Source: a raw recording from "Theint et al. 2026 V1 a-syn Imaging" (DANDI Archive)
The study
The authors inject primary visual cortex (V1) of Thy1-jRGECO1a mice with alpha-synuclein pre-formed fibrils, which seed aggregates like those of Lewy body dementias, or with a control solution, and image the awake mice through a cranial window over the following months.

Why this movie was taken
It is one of many recordings made to compare spontaneous and visually evoked activity, and was not chosen for what it shows. Mouse 123, awake and head-fixed, 8 months after injection; fibrils or control is not stated. Two-photon imaging in V1, 40 µm deep. jRGECO1a brightens when neurons and their processes fire; aggregates are not reported. Left: fluorescence. Right: dF/F against each pixel's 30th percentile in the clip, black 0% to white +60%; faint flickering grain is photon noise. By protocol, gratings drifting in one of 8 directions were shown to the opposite eye for 1 s, with 3 s of gray between; onsets and directions are not in the file. The clip covers 59.6 s of a longer recording: 150 frames, each averaging 4 raw frames taken at 10 per second (0.4 s per frame). Pixels are 1.1 µm. Frames are aligned and smoothed; motion in depth and bleaching are uncorrected.

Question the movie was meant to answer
Which neurons or processes in this field, if any, change in fluorescence while gratings are shown, when, and how strongly?

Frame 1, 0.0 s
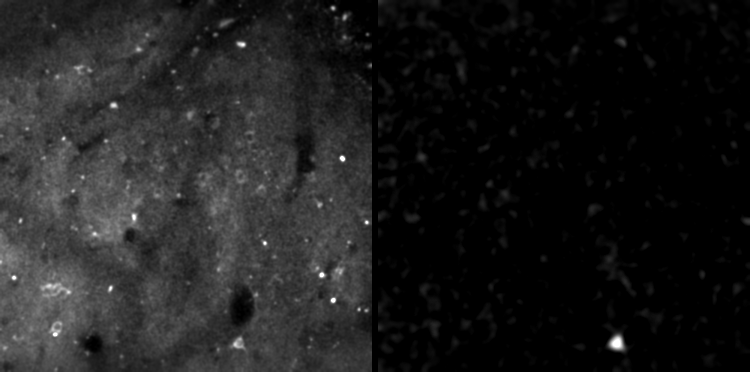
This is the superficial cortex of awake mouse V1. At 40 µm the plane probably lies in layer 1, a felt of apical dendrite tufts from deeper pyramidal neurons, incoming axons and few cell bodies. Visual drive and feedback converge on these processes; when they depolarise or spike, calcium enters and jRGECO1a brightens. In Thy1-jRGECO1a mice its signal then halves in only about 0.11 to 0.18 s [PMC6181368]. The experiment asks which processes follow drifting gratings, and ultimately whether seeded alpha-synuclein alters that activity; this animal's treatment is not stated.

The neuropil fills the field with diffuse baseline fluorescence, interrupted by dark ovals and streaks that are probably blood vessels, which lack indicator. A few cells appear as faint rings, as expected when jRGECO1a is excluded from the nucleus. The compact bright spots show no matching dF/F, so brightness alone does not mark activity; they are probably unresponsive indicator stored in lysosomes, as described for jRGECO1a [PMC4846379], or age-related autofluorescence.

Activity is sparse. One small triangular cell, probably a neuronal soma, beside the largest vessel profile is already strongly active, near the +60% ceiling. A faint branched patch farther along the tissue, just above noise, may be dendrite, but its link to that cell is unproven. With no onset marked, the cell's activity could be spontaneous or evoked.

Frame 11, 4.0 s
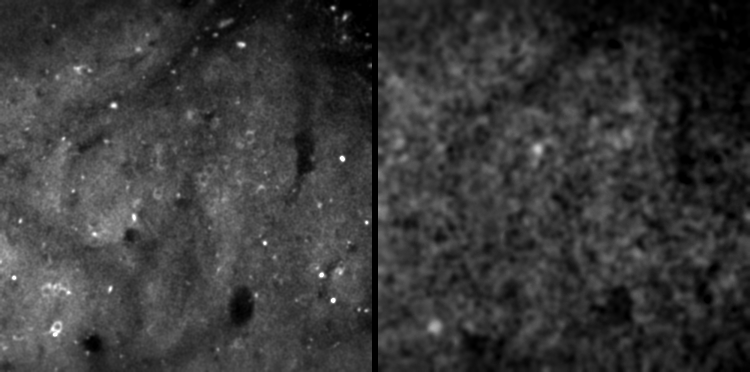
The superficial neuropil shifts from near silence to broad, fluctuating activity. Diffuse dF/F rises across the tissue at 0.8 s, is almost gone at 1.6 s, returns from 2.4 to 3.2 s, drops again at 3.6 s and is up once more at 4.0 s, while the large vessel profiles stay dark. Shared synaptic drive to many fine processes, from a grating or from arousal, would do this. The cells, vessels and bright spots keep their outlines as the neuropil brightens, so a change in calcium is likelier than brain motion in depth. Without onsets no single rise can be called evoked.

Local signals sit on top of this. At 2.0 s a central ring-shaped cell and an elongated process below it, probably dendrite, brighten together; at 2.8 s a row of other spots stands out in the same region, mostly faded by 3.2 s. The lowest ring-shaped cell near the smaller round vessel brightens repeatedly, to about 30% at 0.8 s and 35% at 2.4 and 4.0 s, with near silence between, so it probably fires in separate bursts.

The triangular cell's signal falls to the level of the surrounding tissue by 0.8 s. Its outline stays in place as a dimmer shape, as expected when calcium is cleared after firing.

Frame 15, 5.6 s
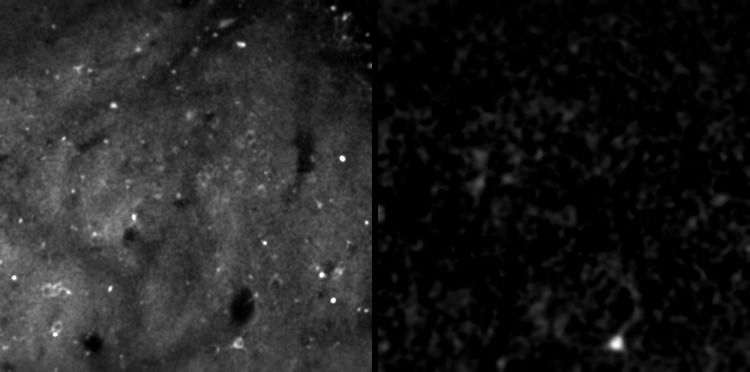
The whole field's dF/F climbs to a broad peak at 4.8 s, nearly 20% above baseline and the largest so far, drops at 5.2 s and is almost gone by 5.6 s. A fall this fast fits jRGECO1a, whose signal in Thy1 mice halves in under 0.2 s [PMC6181368], so most of the drive to these processes must have stopped soon after the peak.

As the neuropil quiets, the triangular cell near the largest vessel fires again, reaching about 50% at 5.6 s with a thin curved process, probably a dendrite, lit beside it. Its body and its neighbours keep the same position and outline before and after; only its brightness changes. A burst of spikes is therefore much likelier than a different slice of tissue moving into view, and this neuron is evidently not bound to the common wave.

The ring-shaped cells near the smaller round vessel also keep their outlines at 5.6 s, which supports separate bursts in the lowest of them. Small spots among the central rings at 4.4 and 4.8 s stand out above the diffuse rise and are probably local calcium signals in cells or processes. Nothing here can be tied to a grating.

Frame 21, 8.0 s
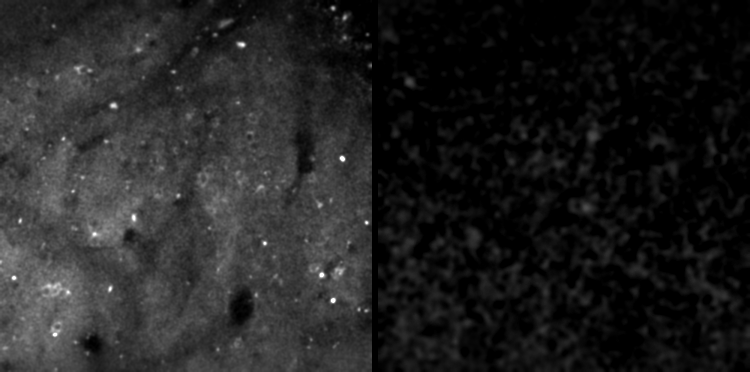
The superficial neuropil goes through another brief, field-wide wave. It is almost silent at 6.0 s, begins to rise at 6.4 s, is broadly elevated at 6.8 and 7.2 s, and has largely fallen back by 8.0 s. The largest vessel profile stays dark throughout, as expected for tissue without indicator. Shared synaptic drive is the likely cause. The wave follows the 4.8 s peak by only about 2.4 s, so the two cannot both be responses to grating onsets about 4 s apart; at least one is probably spontaneous or driven by behavioural state.

Spots in the central tissue, with a patch just above that vessel, stand out at 6.8 s, but mostly fade by 7.2 s, when others appear farther up the tissue. Different small processes or cells probably have brief calcium signals in turn. One of the upper ring-shaped cells near the smaller round vessel stays raised through both frames.

The triangular cell fades through 6.0 s to the level of its surroundings at 6.4 s and is silent at 8.0 s, while its dim outline remains, consistent with calcium clearance after its burst.

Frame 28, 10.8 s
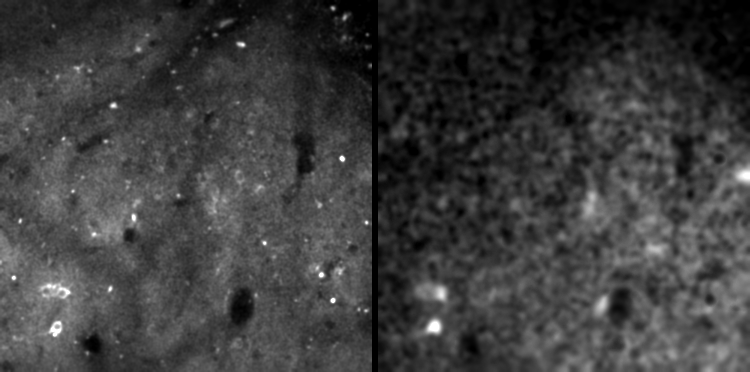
The superficial network falls quiet and then enters its strongest local activation since the first frame. A weak diffuse rise at 8.4 s fades through 8.8 s, and the neuropil is almost silent at 9.6 and 10.0 s. Activity then returns at 10.4 s, mainly on the side nearer the largest vessel, and by 10.8 s it is broad, still about three to four times stronger there than on the far side. Input to this plane can thus favour one part of the field.

The ring-shaped cells near the smaller round vessel, only faintly raised at 10.4 s, reach high dF/F at 10.8 s, the lowest one at the ceiling and one upper cell near 45%. Their rims brighten around dark centres, as expected for neurons with indicator-free nuclei, and a thin process runs out from the lowest cell. Outlines are the same in both frames and only brightness changes, so a near-synchronous burst of firing from shared input is likely.

Central patches and a spot at the field's edge also brighten, as does a beaded strip flanking the largest vessel. That strip is probably a neuronal process beside the vessel wall, since the vessel profile itself stays put. Without onsets, a grating response remains unproven.

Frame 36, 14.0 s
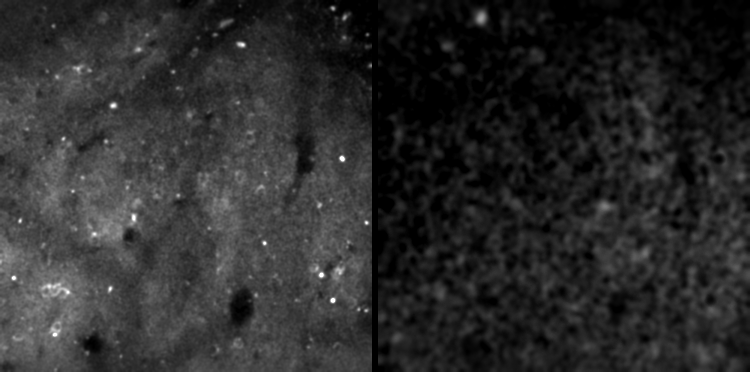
The superficial neuropil falls silent almost at once after the 10.8 s peak, while single cells follow their own time courses. Diffuse dF/F is nearly gone by 11.2 s, which fits jRGECO1a in Thy1 mice, whose signal halves in under 0.2 s [PMC6181368], if the shared drive ended abruptly. The strip beside the largest vessel also dims, with the vessel profile unchanged. The lowest ring-shaped cell dims more gradually, from about 60% to 30% at 11.2 s, 20% at 11.6 s and near baseline by 12.0 s, so it probably kept firing at a falling rate.

At 11.6 and 12.0 s one central ring-shaped cell and a short attached process brighten well above quiet neuropil, then fade by 12.4 s. Its outline is visible before and after, making this a clear candidate for firing in a single neuron.

A diffuse rise then starts on the side far from the largest vessel at 12.8 s, peaks across the whole field at 13.2 s with another central ring standing out, and by 14.0 s persists mainly on the opposite side. The active zone thus crosses the field, roughly 0.4 mm, in about a second, in keeping with activity spreading through superficial cortex or with inputs arriving in sequence. No grating link can be shown.

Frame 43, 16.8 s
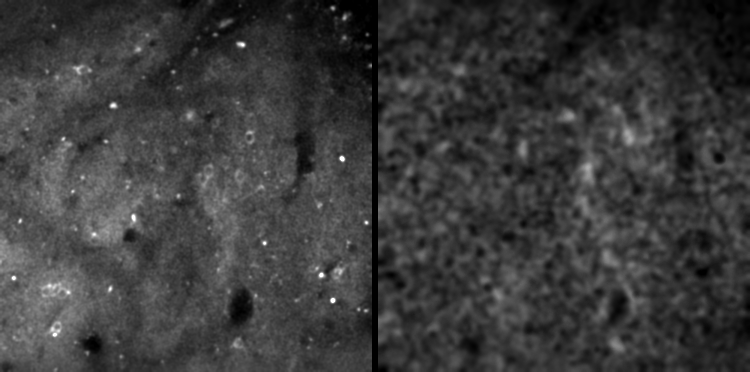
The superficial neuropil goes quiet, then the whole field brightens abruptly. The earlier diffuse rise lingers through 14.4 s on the side with the elongated vessel profile, fades by 14.8 s and is almost gone at 15.2 s. A spot at the field's edge dims across 14.4 to 15.2 s, compatible with falling calcium in a single cell or process.

In quiet tissue, the branched bright structure far from the largest vessel reaches about 43% at 15.2 s and dims over the next 0.8 s. Its rim, dark centre and short processes mark it as a probable neuron, an angular one, and a ring-shaped neighbour just below it had brightened briefly at 14.4 s. One small central spot stands out at 16.0 s and has largely faded by 16.4 s. Such isolated signals probably reflect firing or local calcium entry in single cells.

At 16.8 s dF/F rises almost everywhere within one frame, strongest in central patches, and a thin process beside the largest vessel and the triangular cell below it brighten too. Cells and vessel profiles keep their positions, so shared synaptic drive explains this best. The rise falls 12 s after the 4.8 s peak, a multiple of the 4 s grating cycle, but waves between them did not, so a grating link stays open.

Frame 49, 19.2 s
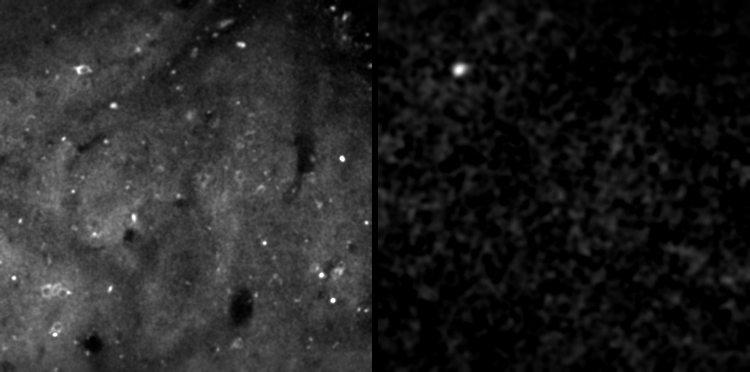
The superficial neuropil falls silent while a few cells follow slower courses, and then one neuron becomes strongly active. Diffuse dF/F weakens at 17.2 s and is nearly gone by 17.6 s. The triangular cell below the largest vessel instead peaks at about 17.2 s and dims step by step to a trace at 18.4 s. Because jRGECO1a itself clears faster than this, the neuron probably kept firing at a declining rate after the common drive had stopped. A patch near the field's edge on the angular neuron's side fades equally slowly, whereas the ring-shaped cell between the central rings and the elongated vessel, already bright at 16.8 s, stays so at 17.2 s and is almost gone by 17.6 s.

At 18.8 s the angular neuron nears the dF/F ceiling and stays high at 19.2 s, although a brief diffuse rise, spread over most of the field but weakest around this neuron, has subsided by then. Its rim and short processes brighten around a dark centre at an unchanged position, as expected for a soma firing a burst. Its strong signal where the neuropil is weak shows that it is not just reporting its surroundings. No grating link can be shown.

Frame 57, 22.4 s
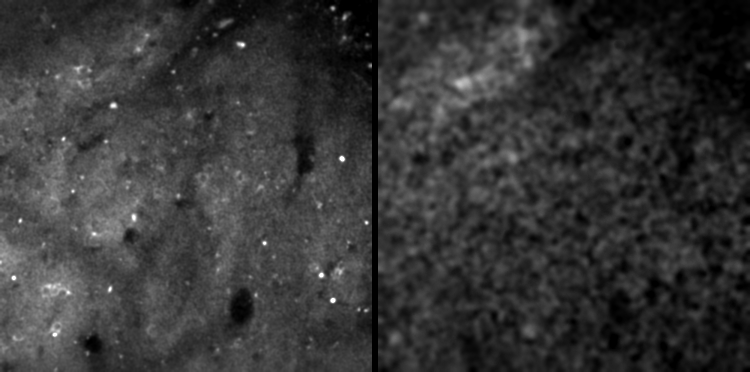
The strongly active neuron far from the largest vessel falls silent, and the neuropil then brightens from its side of the field. The angular cell's dF/F drops from near 50% at 19.2 s to about 20% at 19.6 s and is gone by 20.4 s, while its rim dims but stays recognisable in the same place. Calcium clearance after a burst fits this course.

With the neuropil almost silent, the compact structure in the upper-central tissue, faint at 20.4 s, peaks near 24% at 20.8 s and is weaker by 21.2 s, probably a local calcium signal in a small cell or process with its own input. It had also been bright at 4.8 and 16.8 s, so its three peaks lie at multiples of 4 s from one another, a hint of grating drive.

At 22.0 s diffuse dF/F rises on the angular neuron's side only, and by 22.4 s it covers most of the field, strongest in a band beside that neuron. The outlines of this neuron and of the vessels are unchanged, so spreading or sequentially arriving synaptic drive is the better explanation. The neuron itself is only modestly raised, about 20%, so most of this signal belongs to neuropil processes. No grating link can be shown for the wave.

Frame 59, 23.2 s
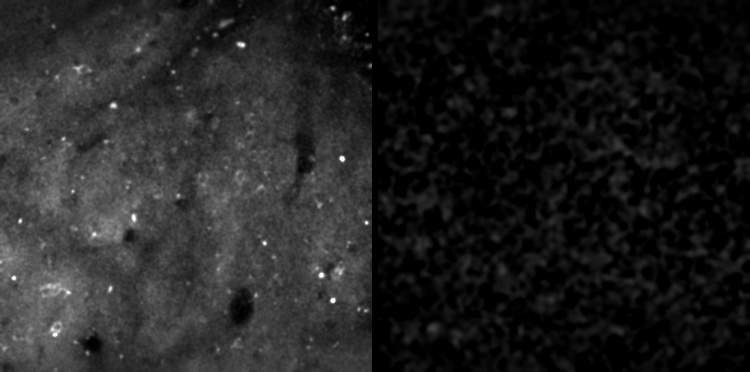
The superficial neuropil completes another brief wave and falls almost silent by 23.2 s. The strong band beside the angular neuron is largely gone at 22.8 s, while diffuse dF/F is now stronger on the opposite side, nearer the largest and elongated vessels. Within one more frame that rise collapses too. Activity has therefore crossed the field, roughly 0.4 mm, in under a second, in the same direction as the 12.8 to 14.0 s wave, in keeping with a spreading wave or with inputs reaching different groups of processes in turn. The collapse is within the speed of jRGECO1a clearance once drive stops, and no cell outline changes with it.

The lowest ring-shaped cell near the smaller round vessel brightens to about 35% at 22.8 s, three times its surroundings, leaving only a trace at 23.2 s. Its rim is the same shape in both frames and simply brighter in the first, so a small burst of firing during the wave is likely. One central ring and a spot at the field's edge are raised at 22.8 s as well. No grating link can be shown.

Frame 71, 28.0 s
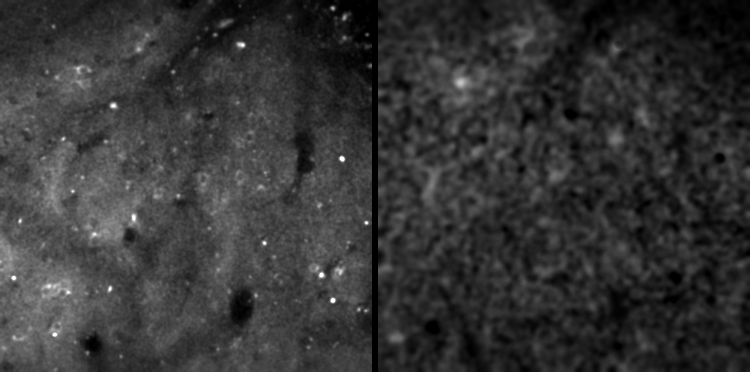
The superficial network gives a sequence of sparse single-cell signals, then another broad rise. One central ring-shaped cell, with an indicator-free centre and a short process, brightens at 23.6 s, peaks above 40% at 24.0 s, far above the weak diffuse rise around it, and has largely faded by 24.8 s while its ring persists. A brief burst of firing is likely; it is the same cell that was active at 11.6 to 12.0 s.

A second small spot, farther up the central tissue, is bright at 24.8 s and then dims, consistent with falling calcium. The triangular cell below the largest vessel brightens at 25.6 s, stays raised through 26.8 s and is nearly gone by 27.2 s, again outlasting quiet neuropil.

By 28.0 s diffuse dF/F is broad and strongest around the angular neuron. The bright spot and branched process on that side belong to the ring-shaped neighbour just below that neuron and a neurite beside it. The angular neuron keeps its outline. The lowest ring-shaped cell also keeps its shape but its rim is at its dimmest, so it is silent during this wave. Shared drive therefore reaches some cells and not others. Whether a grating started this rise cannot be told from it alone.

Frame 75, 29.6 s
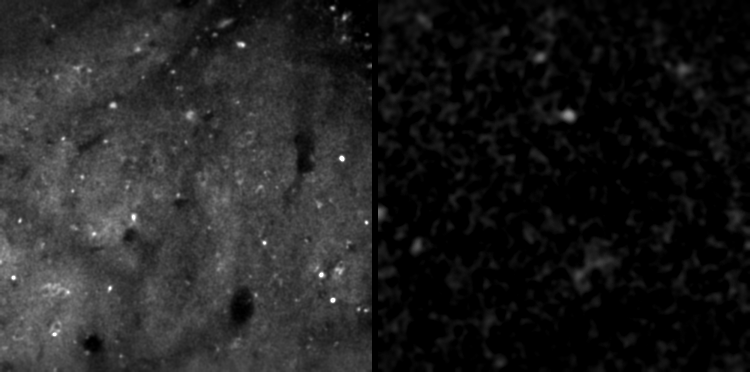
The superficial neuropil falls silent in steps, leaving one small cell or process strongly active. Diffuse dF/F contracts by 28.4 s to a band on the angular neuron's side, becomes weak but even across the field at 28.8 and 29.2 s, and is almost gone by 29.6 s. The bright spot and branched process seen beside the angular neuron at 28.0 s are lost within one frame, a speed that jRGECO1a in Thy1 mice allows, so brief calcium signals there remain the likely reading.

At 28.8 s the central ring-shaped cell that fired at 24.0 s is modestly raised. In the upper-central tissue the compact structure, dim in fluorescence at 28.8 s, brightens sharply to nearly 30% at 29.2 s and stays there at 29.6 s while the neuropil around it goes silent. The central rings and vessels keep their outlines through that step, so this is a calcium signal in the structure itself, outlasting the common wave. It has now peaked at 4.8, 16.8, 20.8 and 29.2 to 29.6 s, at much the same point of a 4 s cycle each time, which makes it a candidate for grating drive. Fainter spots and a weak patch just above the largest vessel also stand out.

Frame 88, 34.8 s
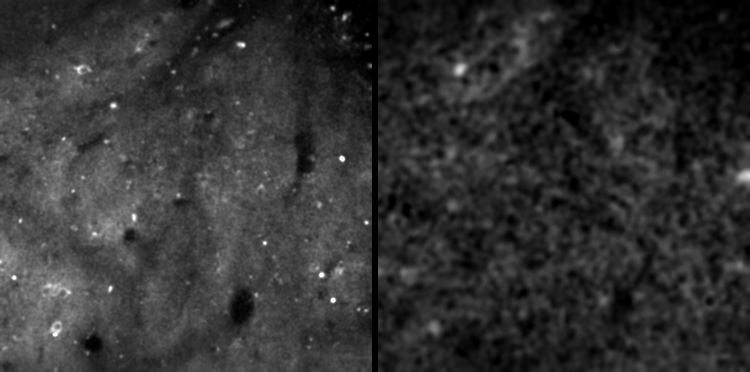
The superficial neuropil passes from almost complete silence at 30.4 and 30.8 s into three short rises. The first begins at 31.2 s on the side with the largest and elongated vessel profiles, covers the field at 31.6 to 32.0 s and fades by 32.4 s. A second peaks at 33.2 s and has collapsed by 34.0 s, and a third fills the field abruptly at 34.8 s. Rises only about 1.6 s apart cannot all be separate grating responses, so much of this drive is probably spontaneous or tied to the animal's state.

When the neuropil is quiet at 34.0 s, the angular neuron far from the largest vessel stands out at nearly 30%. It is silent at 34.4 s and brighter again, about 40%, at 34.8 s, so it probably fires two separate bursts. The lowest ring-shaped cell near the smaller round vessel is raised at 33.2 and 34.8 s and weakly between, compatible with intermittent firing, and a spot at the field's edge is bright at 34.8 s.

The compact upper-central structure fades through 30.0 s and is silent by 30.4 s, fitting calcium clearance. At 34.8 s the central rings are dim but keep their outlines. No grating link can be shown.

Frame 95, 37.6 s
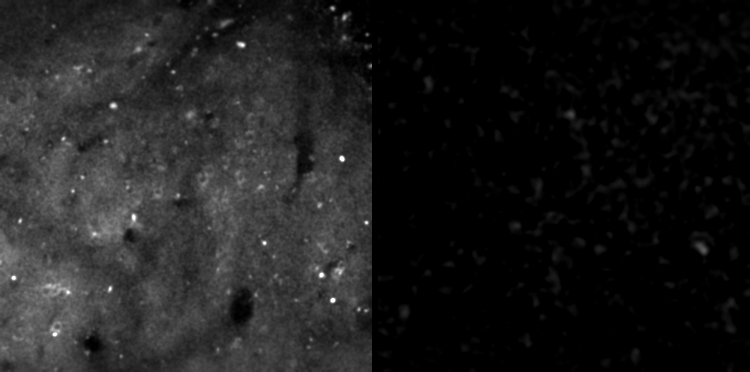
The superficial network settles after the 34.8 s rise, then produces another brief wave in which different single cells light up one after another. The angular neuron is already weak at 35.2 s and dims further to a trace at 36.0 s, with its outline recognisable throughout, so calcium clearance after firing is likely. A spot at the field's edge fades over the same frames.

By 36.8 s diffuse dF/F is broad again, about 12%. One central ring-shaped cell stands out at more than 40%, as does a spot at the tip of the elongated vessel. At 37.2 s both have dimmed, while a neighbouring central ring and a small branched structure among the bright spots near the opposite edge brighten to about 45 and 50%, probably successive calcium transients in different neurons under a common drive.

At 37.6 s almost all dF/F vanishes within one frame, leaving only a trace at that last structure. The central rings and the angular neuron's outline remain in place, so nothing has left the plane. Given the fast clearance of jRGECO1a in Thy1 mice [PMC6181368], the drop means that input to nearly the whole field stopped together. No grating link can be shown for this wave alone.

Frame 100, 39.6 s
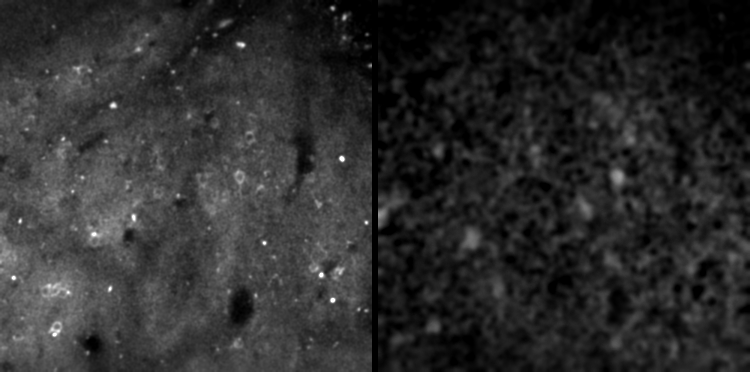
The superficial neuropil recovers from near silence in a gradual build-up, and different cells join at different moments. The small structure among the bright spots near the field's edge keeps a trace at 38.0 s after the rest has gone dark, which fits calcium clearance. Diffuse dF/F returns very weakly at 38.4 s on the side with the largest and elongated vessels, is faint everywhere by 38.8 s and is broad by 39.6 s.

At 39.2 s the triangular cell below the largest vessel, the lowest ring-shaped cell and one central ring-shaped cell stand out. By 39.6 s the triangular cell has weakened against a rising background and the lowest ring is little changed, while the central ring strengthens to about 33%; it is the cell that flared at 24.0 s. These separate courses, in cells whose outlines stay fixed, favour cell-specific firing. The angular neuron takes no part: its rim is dim and its dF/F near zero.

This rise follows the 36.8 s one by under 3 s, too soon for both to be grating responses.

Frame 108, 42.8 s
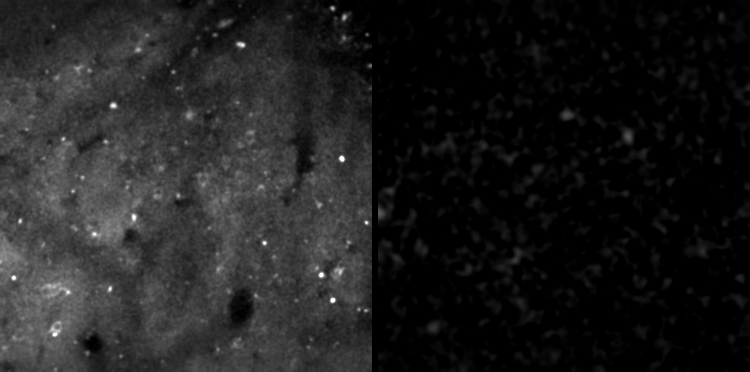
The superficial neuropil goes quiet, gives two short waves and goes quiet again, while the triangular cell below the largest vessel follows its own course. Diffuse dF/F drops at 40.0 s and is almost gone by 41.2 s, peaks at 41.6 s mainly on the angular neuron's side, dips at 42.0 s and is up again, more evenly, at 42.4 s. The triangular cell is bright in quiet tissue at 40.4 s, near 40%, fades to 41.2 s, then brightens again to the same level at 42.0 s and is gone by 42.8 s. It probably fired two bursts of its own.

At 42.0 s, with the neuropil low, a long thin patch beside the largest vessel lights up above the triangular cell; it may be dendrite, though its link to that cell is unproven. An upper central ring-shaped cell is also bright from 41.6 s, peaks at 42.0 s and keeps a trace to 42.8 s. The lowest ring is raised from 41.6 to 42.4 s, and another central ring only at 42.4 s. These staggered signals favour cell-specific activity.

By 42.8 s the wave has vanished and the compact upper-central structure is weakly raised; the central rings keep their outlines. The 39.6 and 41.6 s rises are too close for separate grating responses.

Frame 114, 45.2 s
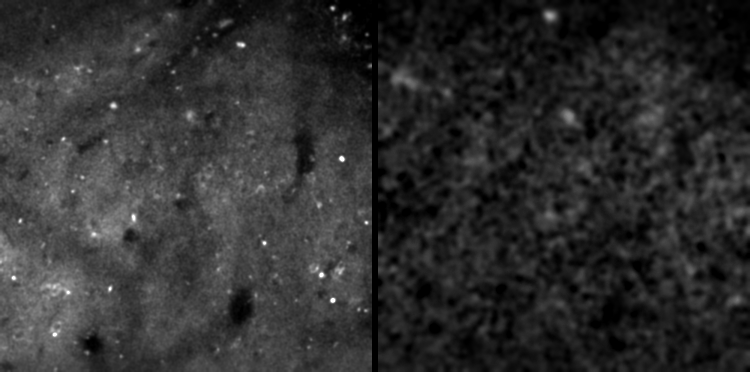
The superficial neuropil stays almost silent through 43.6 s, flickers on for one frame and then enters a more lasting rise. The weak field-wide dF/F at 44.0 s is nearly gone by 44.4 s, a pulse brief enough to need only a short volley of shared input given the fast clearance of jRGECO1a in these mice. The angular neuron, the lowest ring-shaped cell and an edge spot each reach about 20% during it. At 44.8 s diffuse dF/F returns and it persists at 45.2 s, with a patch near the elongated vessel. These onsets, 0.8 s apart, cannot both be responses to separate gratings.

The compact upper-central structure follows its own course. Its trace from 42.8 s fades by 43.6 s, it takes no part in the 44.0 s flicker, then it brightens to nearly 25% at 44.8 s and slightly more at 45.2 s. The central rings and vessels keep their outlines, so this is renewed local calcium entry. The timing again matches its earlier peaks modulo 4 s, which strengthens the case for grating drive.

At 45.2 s an edge spot and a patch near the field's edge beyond the angular neuron appear, while that neuron itself is silent. The patch therefore belongs to other cells or processes.

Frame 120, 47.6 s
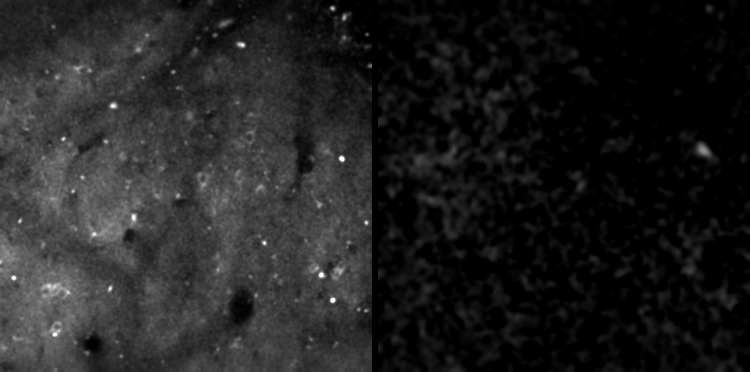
The superficial neuropil falls silent within one frame after 45.2 s, while the compact upper-central structure stays active through 46.0 s and sinks to the level of its surroundings by 46.4 s. Outlasting both the wave and the indicator's own clearance, it probably has sustained input of its own. The triangular cell below the largest vessel is briefly raised at 45.6 s.

At 46.4 s a broad wave returns, with a thin angled process, possibly dendrite, just above the largest vessel and a spot beside the elongated one at about 40%. An upper central ring-shaped cell is already bright and one beside it joins at 46.8 s, when the process has faded; both dim at 47.2 s as a spot farther up brightens. The triangular cell and one upper ring near the smaller vessel are raised at 46.8 s too. This succession in cells with fixed outlines suggests cell-specific firing under a shared drive.

By 47.6 s weak diffuse dF/F remains mainly on the side away from the elongated vessel. The spot beside that vessel, weaker at 46.8 and 47.2 s, stands out again, perhaps from renewed firing. The 44.8 and 46.4 s rises are too close for separate grating responses, so at most one of them was evoked by an onset.

